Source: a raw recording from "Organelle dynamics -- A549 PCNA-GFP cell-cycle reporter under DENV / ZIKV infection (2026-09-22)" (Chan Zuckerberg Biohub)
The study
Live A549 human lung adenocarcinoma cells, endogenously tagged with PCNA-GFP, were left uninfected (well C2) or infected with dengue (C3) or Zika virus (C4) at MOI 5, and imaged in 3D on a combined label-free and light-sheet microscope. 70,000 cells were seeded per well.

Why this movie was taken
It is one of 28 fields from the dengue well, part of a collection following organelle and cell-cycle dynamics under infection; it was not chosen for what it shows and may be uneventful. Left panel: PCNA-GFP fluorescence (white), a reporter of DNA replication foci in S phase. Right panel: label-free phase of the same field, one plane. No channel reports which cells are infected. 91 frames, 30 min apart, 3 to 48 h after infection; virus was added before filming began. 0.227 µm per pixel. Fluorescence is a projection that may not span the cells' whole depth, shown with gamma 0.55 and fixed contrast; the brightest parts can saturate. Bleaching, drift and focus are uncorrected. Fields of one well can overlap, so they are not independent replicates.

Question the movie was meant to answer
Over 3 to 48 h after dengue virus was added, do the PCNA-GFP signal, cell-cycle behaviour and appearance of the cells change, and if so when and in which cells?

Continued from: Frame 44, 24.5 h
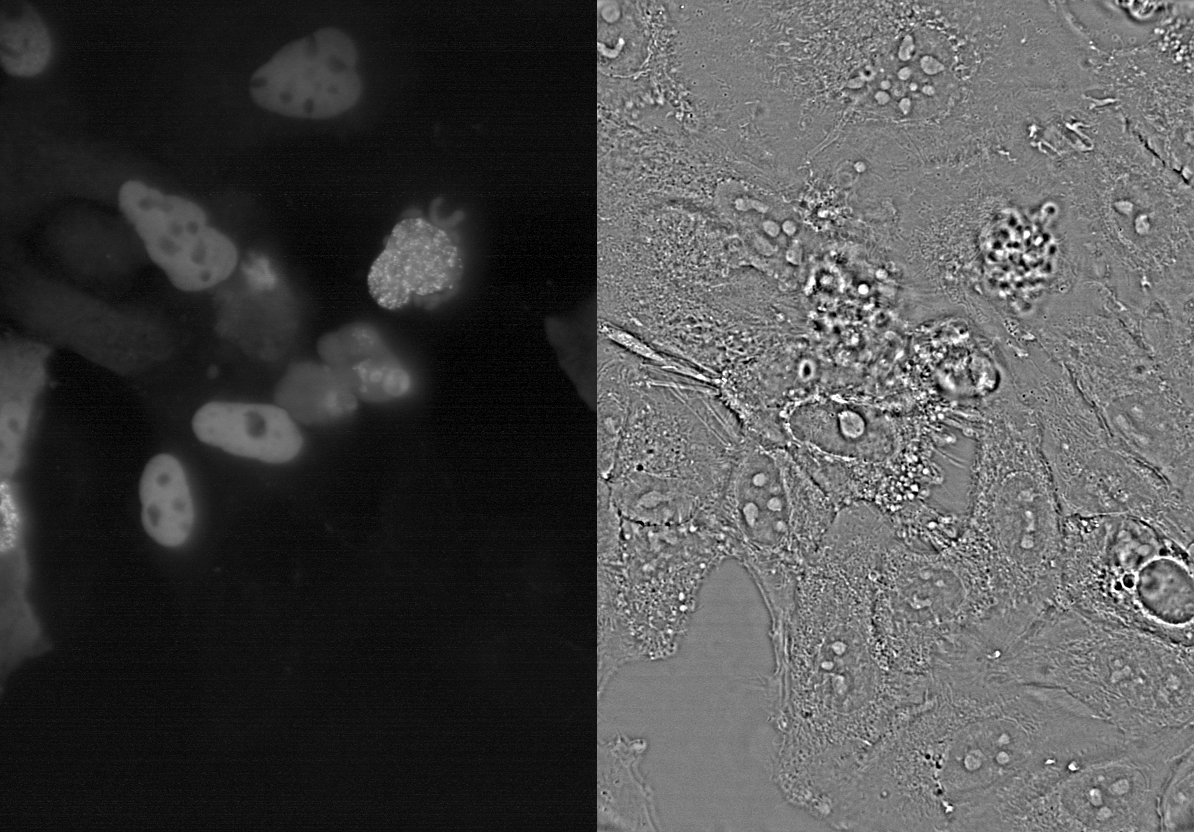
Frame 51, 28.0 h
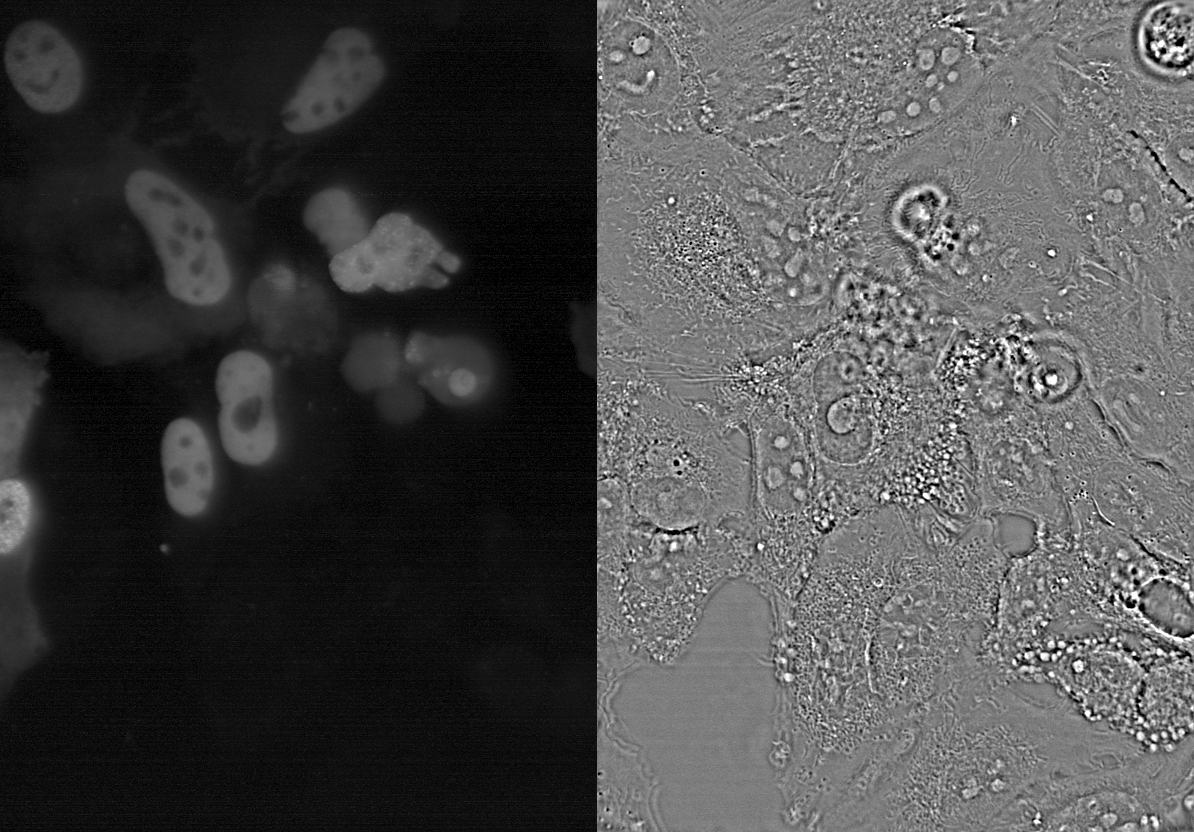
The lobed nucleus has again released much of its focal PCNA. Its dense foci gave way to nearly even signal between 24.5 and 25.0 h, with only fine speckle by 27.0 to 28.0 h. The left-edge nucleus keeps its foci, arguing against a field-wide focus shift. Paused replication or intermittent loading at repair sites would both fit this repeated switching. From 26.0 h the lobed nucleus also grows buds, now two at one end, suggesting a weakened lamina or mechanical strain; its cell has not collapsed. The fourth corpse has rounded and slid to the nucleus's side, still holding leaked PCNA, so engulfment remains unproven.

PCNA-poor cells are dividing. One near the vacuolated cell was rounded at 26.0 h, was two cells joined by a thin bridge at 27.0 h, and is now respreading. A second, at the lower right, rounded by 27.5 h and by 28.0 h lies as two granule-rimmed, touching cells, probably new daughters. The large daughters remain smooth about 12 h after division, consistent with prolonged G1. Division thus continues at 28 h.

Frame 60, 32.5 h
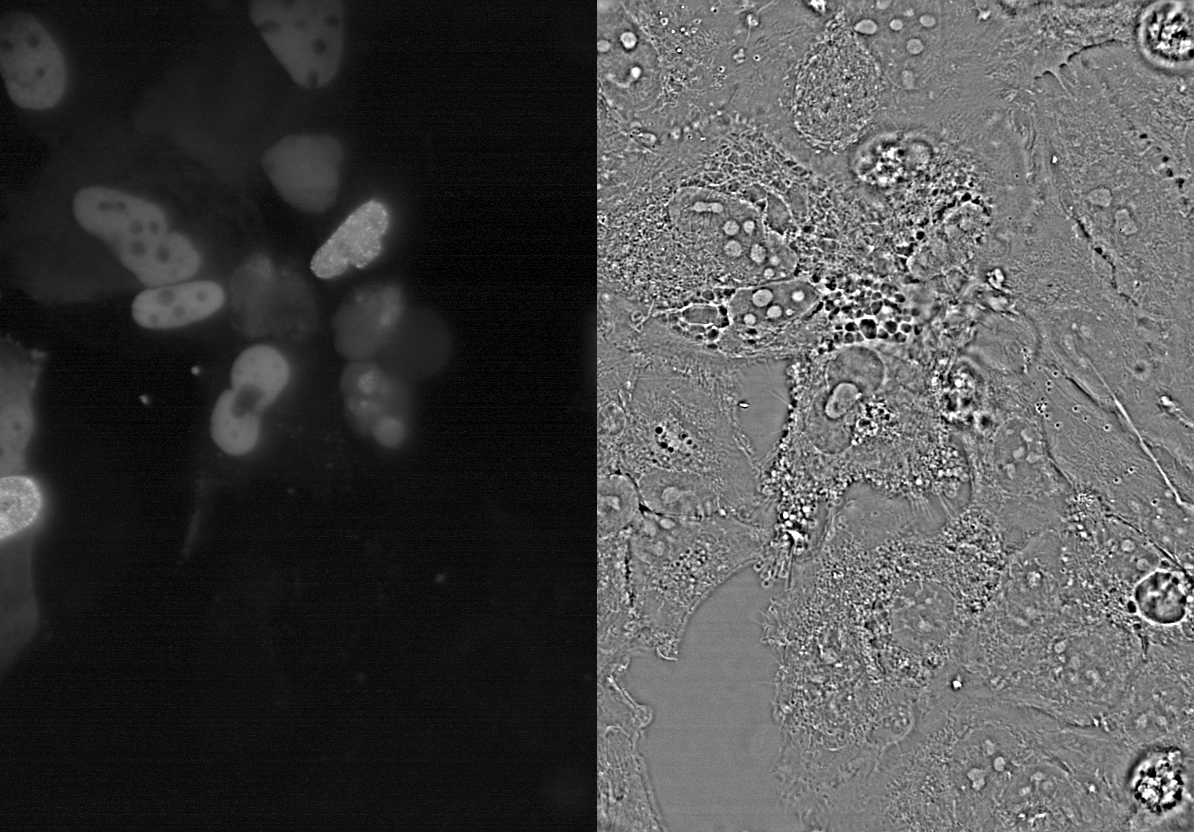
The lobed nucleus has reloaded PCNA and then tightened, while its cell remains attached. Its buds were drawn back by 29.0 h, so transient mechanical strain fits better than a lasting weakness of the lamina. Its PCNA returned to dense foci that sharpened by 31.0 h. From 32.0 h the nucleus is smaller and about a fifth brighter, still speckled at 32.5 h. The kidney-shaped nucleus also refocused before its cell died, so stress or early death is possible, but without blebbing this could equally be a nucleus squeezed or rounded by its moving cell. The fourth corpse has separated from this nucleus, arguing against its engulfment there.

The small oval nucleus swung up against the left large daughter between 30.0 and 31.0 h as its cell pulled away, opening a gap. Large vesicles, probably fluid-filled vacuoles, now crowd the cytoplasm nearby; stress or uptake could cause this, and dengue is unproven. At the lower right, a PCNA-poor cell rounded at 29.5 h, probably for mitosis. The left-edge nucleus still has foci after about 9 h, while both large daughters remain smooth.

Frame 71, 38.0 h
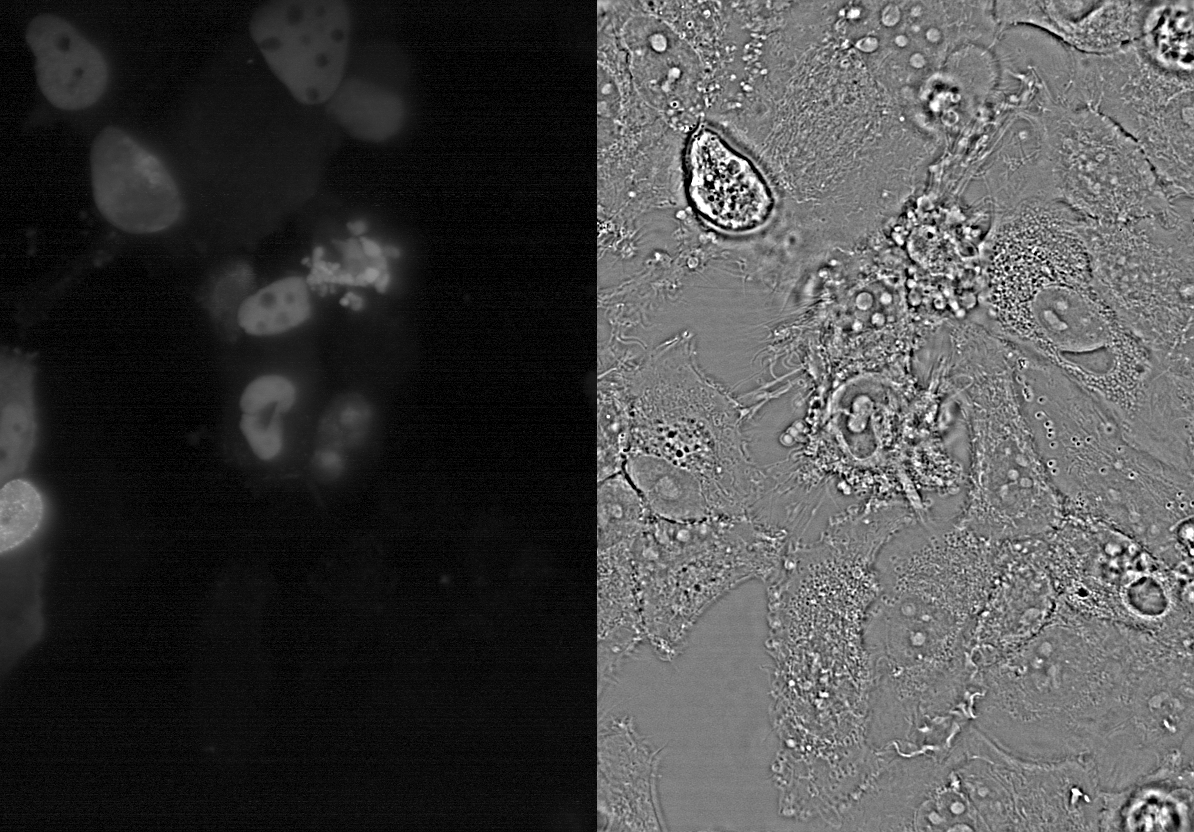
Two more PCNA-positive cells die, most likely by apoptosis. The lobed nucleus first re-expanded by about half, and its foci faded into smooth PCNA with clear nucleolar shadows by 34.5 to 36.0 h. It was bent sharply by 36.5 h and had fragmented into bright clumps within a blebbed body by 38.0 h. Its clamps had therefore largely unloaded before death, so S-phase exit or abandoned replication are both possible.

The left large daughter, smooth since its division about 20 h earlier, retracted and crumpled its nucleus between 35.5 and 36.0 h. PCNA had spilled through its body by 37.0 h, and it is now a rounded, refractile mass. Death is thus not confined to cells with foci, which weakens replication stress as a common cause.

A PCNA-poor cell toward the right edge meanwhile completes a normal mitosis: its nucleoli dissolve by 36.5 h, condensed chromosomes show at 37.0 h, two separated chromosome plates flank a furrow at 37.5 h, and the daughters spread by 38.0 h. Mitosis can therefore still be completed beside dying cells. The large vacuoles had mostly gone by 34.5 h. The cell with the indented nucleus has contracted but keeps nuclear PCNA, so stress or early death is possible. The left-edge nucleus still holds foci.

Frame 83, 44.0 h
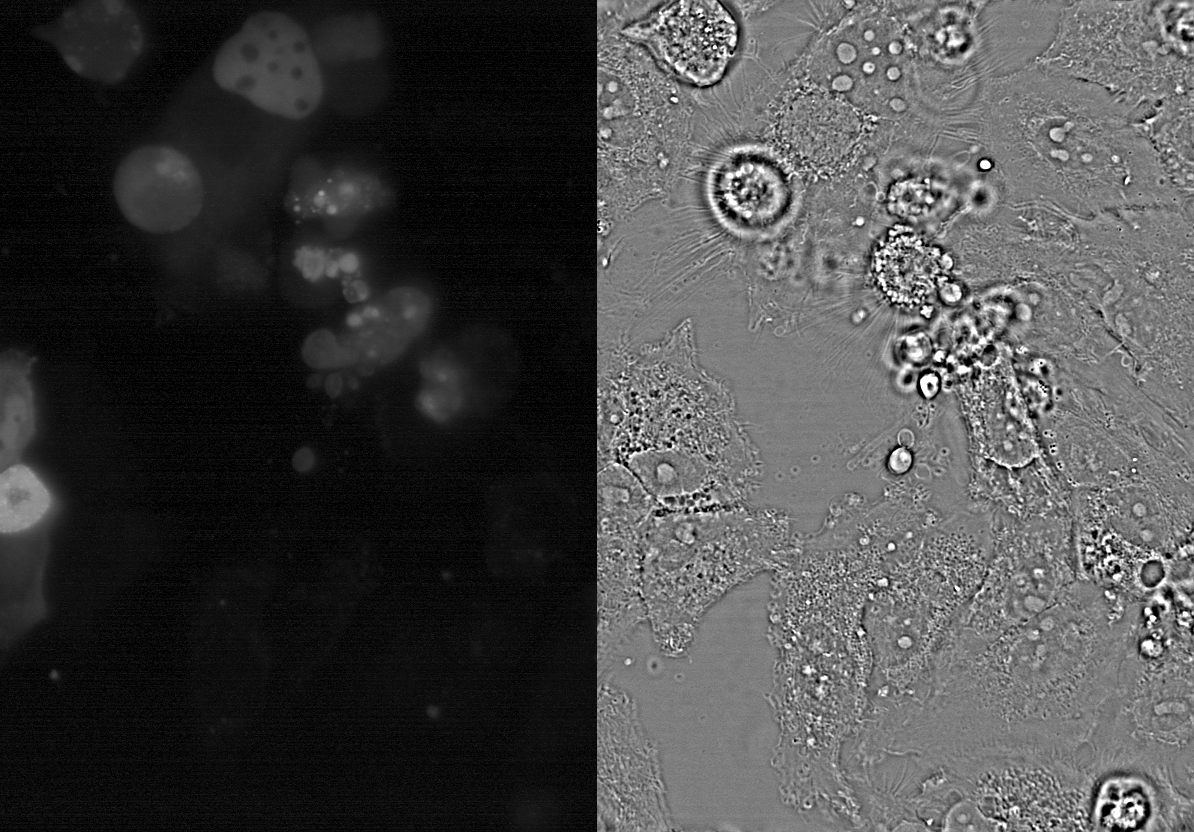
Apoptosis-like death has now reached the cells whose PCNA had stayed smooth. The cell with the indented nucleus, which had been contracting since 38.0 h, kept that nucleus until 40.5 h. By 41.0 h it was a blebbed ball with a compact nucleus, and its PCNA then split into bright clumps and spread through a body shedding vesicles, so its contraction was early death. The small oval nucleus kept clear nucleolar shadows to 43.0 h, then broke into pieces between 43.5 and 44.0 h as its cell shrank. The upper-left cell was spread with a smooth nucleus at 40.0 h; by 40.5 h it was a ball of blebs with its nucleus in bright pieces, and its PCNA has since dispersed through a swelling body, so this was death, not mitosis.

The surviving large daughter remains smooth and spread 28 h after division, suggesting G1 arrest. The left-edge nucleus lost its foci by about 42.5 to 43.0 h, some 19 h after they appeared, possibly S-phase exit, though smoothing also preceded death in the lobed cell. Most PCNA-poor neighbours stay attached, and one at the right edge rounded at 41.5 h and had respread by 42.0 h, probably by dividing. PCNA-bright cells in uninfected fields filmed the same way survive and keep dividing, so illumination alone is a poor explanation, but infection is unmarked here.

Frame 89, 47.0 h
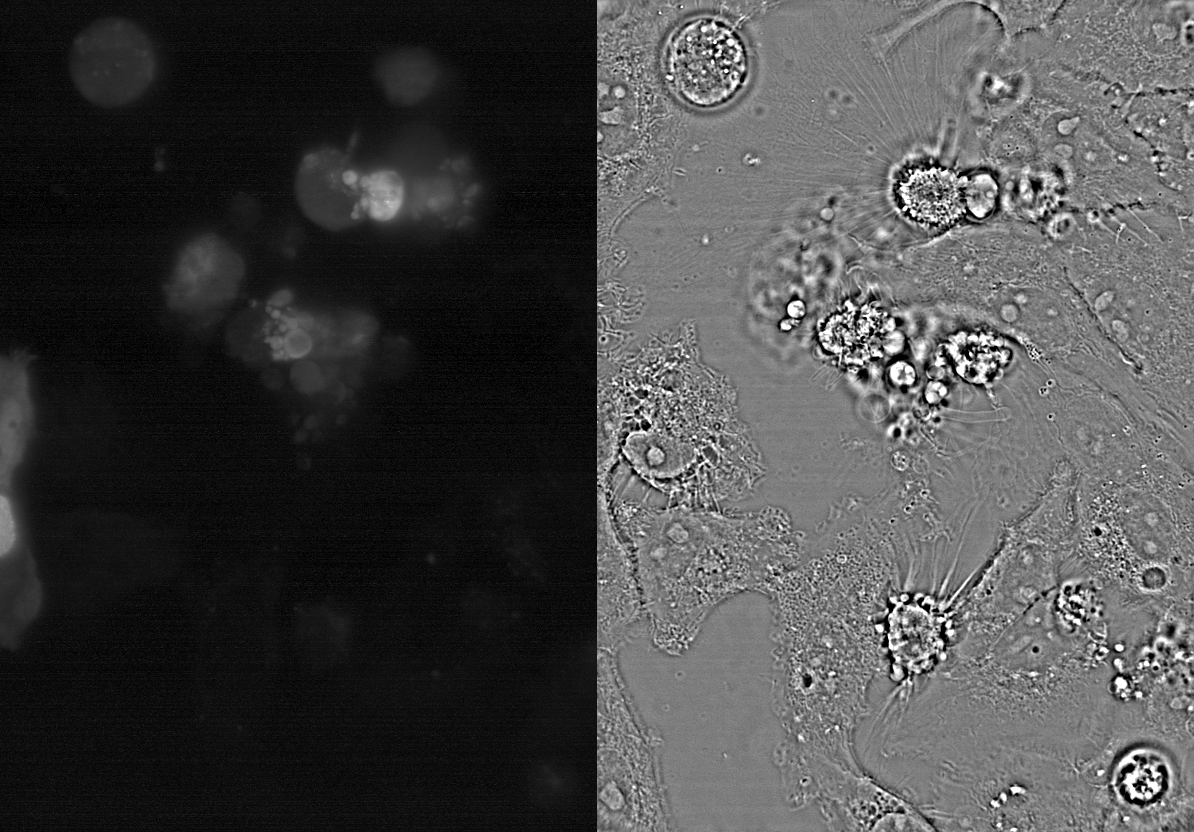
The surviving large daughter has now died, most likely by apoptosis, about 30 h after its division and without visible S-phase foci. Its nucleus kept smooth PCNA and sharp nucleolar shadows through 46.0 h, when its outline had become scalloped. By 46.5 h the broad cell had contracted into a ball trailing long retraction fibres, its nucleus condensed and bright. By 47.0 h a bright nuclear mass and small fragments sit beside a rounded body containing weaker PCNA, suggesting nuclear breakup and leakage. Its spread G1-like state therefore ended in death, so prolonged arrest did not protect it.

Death also reaches a PCNA-poor cell: the one beneath the older corpses, whose cytoplasm had filled with vacuoles, was spread at 44.0 h and a blebbed ball at 44.5 h, leaving bare substrate. Low PCNA expression is thus no guarantee of survival.

The dead sister lifted away: its outline blurred as its PCNA dimmed from 44.5 to 46.0 h, and it was gone at 46.5 h, so detachment explains the fading better than leakage. The rounded upper-left corpse became a smooth sphere. A PCNA-poor cell below rounded and blebbed at 47.0 h; mitosis and apoptosis both remain possible. Most PCNA-poor neighbours stay attached, and the bright left-edge cell persists.

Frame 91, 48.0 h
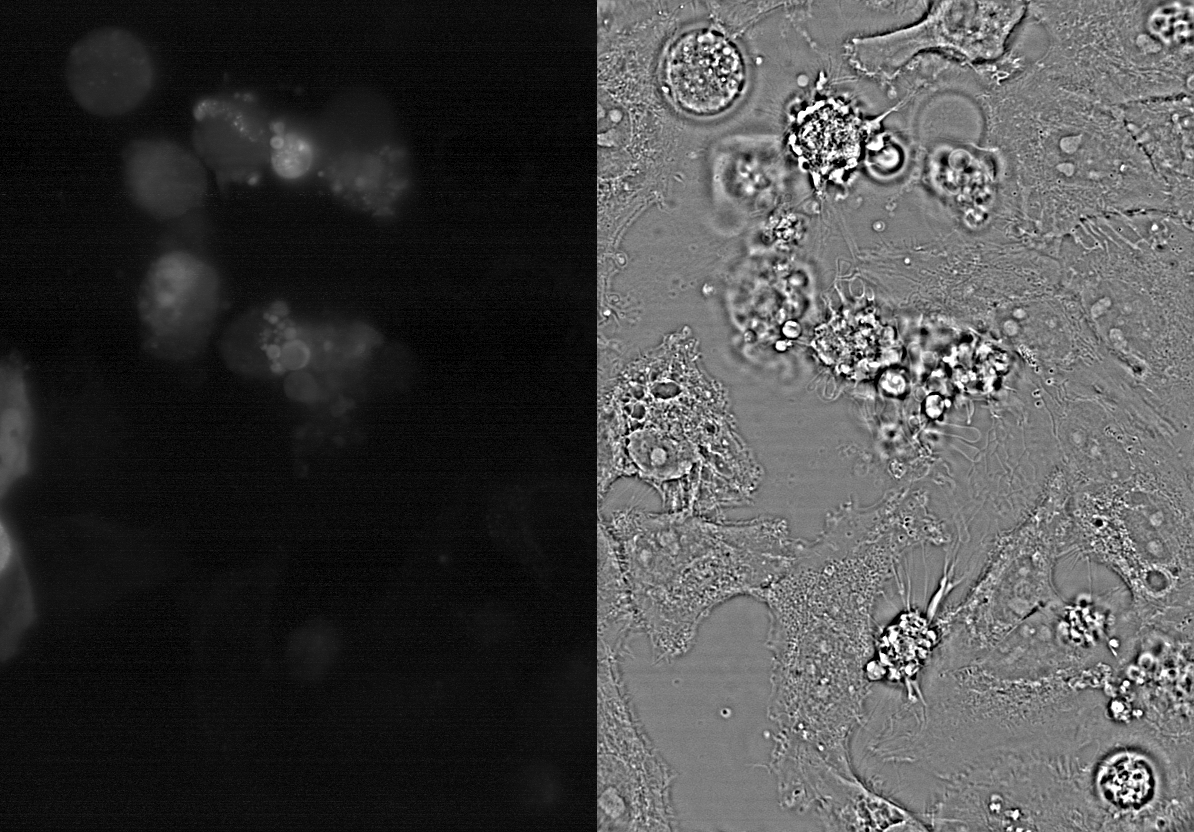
The surviving large daughter's corpse has lost most of its anchorage. The fan of retraction fibres present at 47.0 h was largely gone by 47.5 h, and the body slid about 20 µm, with its condensed nucleus still attached and an older corpse shifting alongside. Its nuclear mass still holds PCNA, so leakage is incomplete. A second PCNA-containing corpse drifted in, out of focus, showing that dead cells are floating free.

The PCNA-poor cell that rounded at 47.0 h shrank further by 47.5 h and stayed a blebbed knot without dividing, so apoptosis is now likelier than mitosis. The vacuolated cell at the left keeps its nucleus, but its vacuoles have enlarged and it is pulling away from its neighbour below, so it may be stressed. At the top, a PCNA-poor cell is spreading into the field.

By 48 h, most initially PCNA-bright cells have died, after early S phases and divisions showed no general block. Whether dengue caused the deaths remains unresolved.

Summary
PCNA-GFP is a replication clamp: it is focal when loaded on replicating DNA and diffuse in nucleoplasm otherwise, so foci usually mark S phase. Early on, these unsynchronised A549 cells cycled. A PCNA-poor cell divided at about 5.5 h, and the kidney-shaped nucleus became focal at 6.5 h. The binucleate cell's two nuclei lost their foci at 10.0 and 11.0 h. It entered mitosis at 15.0 h and by 16.0 h had formed two daughters with one large nucleus each. A multinucleate cell died at 8.5 h. From 20 to 23 h, three neighbouring cells died: two were focal in the preceding half hour, while the triangular nucleus had lost its foci about 4.5 h earlier. No PCNA-bright cell was seen to divide after 16 h, but PCNA-poor cells divided until at least 37.5 h and probably 41.5 h. From 36 h, cells with smooth PCNA died too, including both large daughters (about 36 and 46.5 h) without visible S-phase entry. A vacuolated PCNA-poor cell died at 44.5 h. Dying cells blebbed, their nuclei condensed or fragmented, and PCNA leaked, consistent with apoptosis then secondary necrosis. At 48 h, most PCNA-bright cells are corpses; many PCNA-poor neighbours remain spread.

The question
Partly. PCNA signal, cell-cycle behaviour and appearance all change. S-phase entries (6.5, 11.0 and about 23.5 h), foci lasting to about 42 h in one nucleus, and completed divisions (5.5, 16.0, 19.5, 27.0, 28.0, 37.5 h) show no general block. Deaths come at 8.5 h, 20 to 23 h and 36 to 47 h, mainly in PCNA-bright cells. Intact bright nuclei fall from about 8 to 3, and field PCNA signal at 48 h is about a quarter of its starting level. Two other dengue fields also collect corpses and end at 30 to 45% of their starting signal. Three uninfected fields filmed the same way keep or gain bright nuclei (8 to 11, 7 to 11, 10 to 12), end at about 80 to 140% of starting signal, and still divide late. Light damage or bleaching alone is therefore an unlikely explanation, and the loss goes with the dengue well. It is still one well per condition, the fields may overlap, and infection is unmarked, so no single death can be assigned to virus.

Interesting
1. PCNA-bright cells died more often than PCNA-poor neighbours here, whereas bright cells in the uninfected fields survived. High GFP may therefore mark a cell state or subclone more susceptible to infection, or light and infection may combine. In A549 cells infected at MOI 10, dengue raised stress signalling through phosphorylated eIF2α by 24 h (PMC2045667), a possible but untested route to death. I am fairly confident of the pattern, not of its cause. Endpoint dengue NS3 or envelope staining scored against GFP level, with infected wells kept dark, would test it.

2. Two nuclei that apparently shared one cytoplasm finished S phase about an hour apart, then divided together into two mononucleate daughters. Timing may be set partly within each nucleus, and the daughters may be polyploid and arrested. The lag and division are clear; ploidy and arrest are guesses. DNA-content imaging, a chromosome marker and p53/p21 staining would test them.

3. The kidney-shaped nucleus, the lobed nucleus and the one above it lost and regained foci before their cells died, the last two repeatedly. Neighbouring nuclei kept foci or sharp outlines meanwhile. In the three uninfected fields, with about seven times as much focal-nucleus time, only one brief lapse was found. This could be replication stress or repair-related loading. Confidence is moderate, because the cells are few and local focus could still contribute. Full 3D stacks, EdU pulses, and RPA and γH2AX staining, with and without virus, would test it.

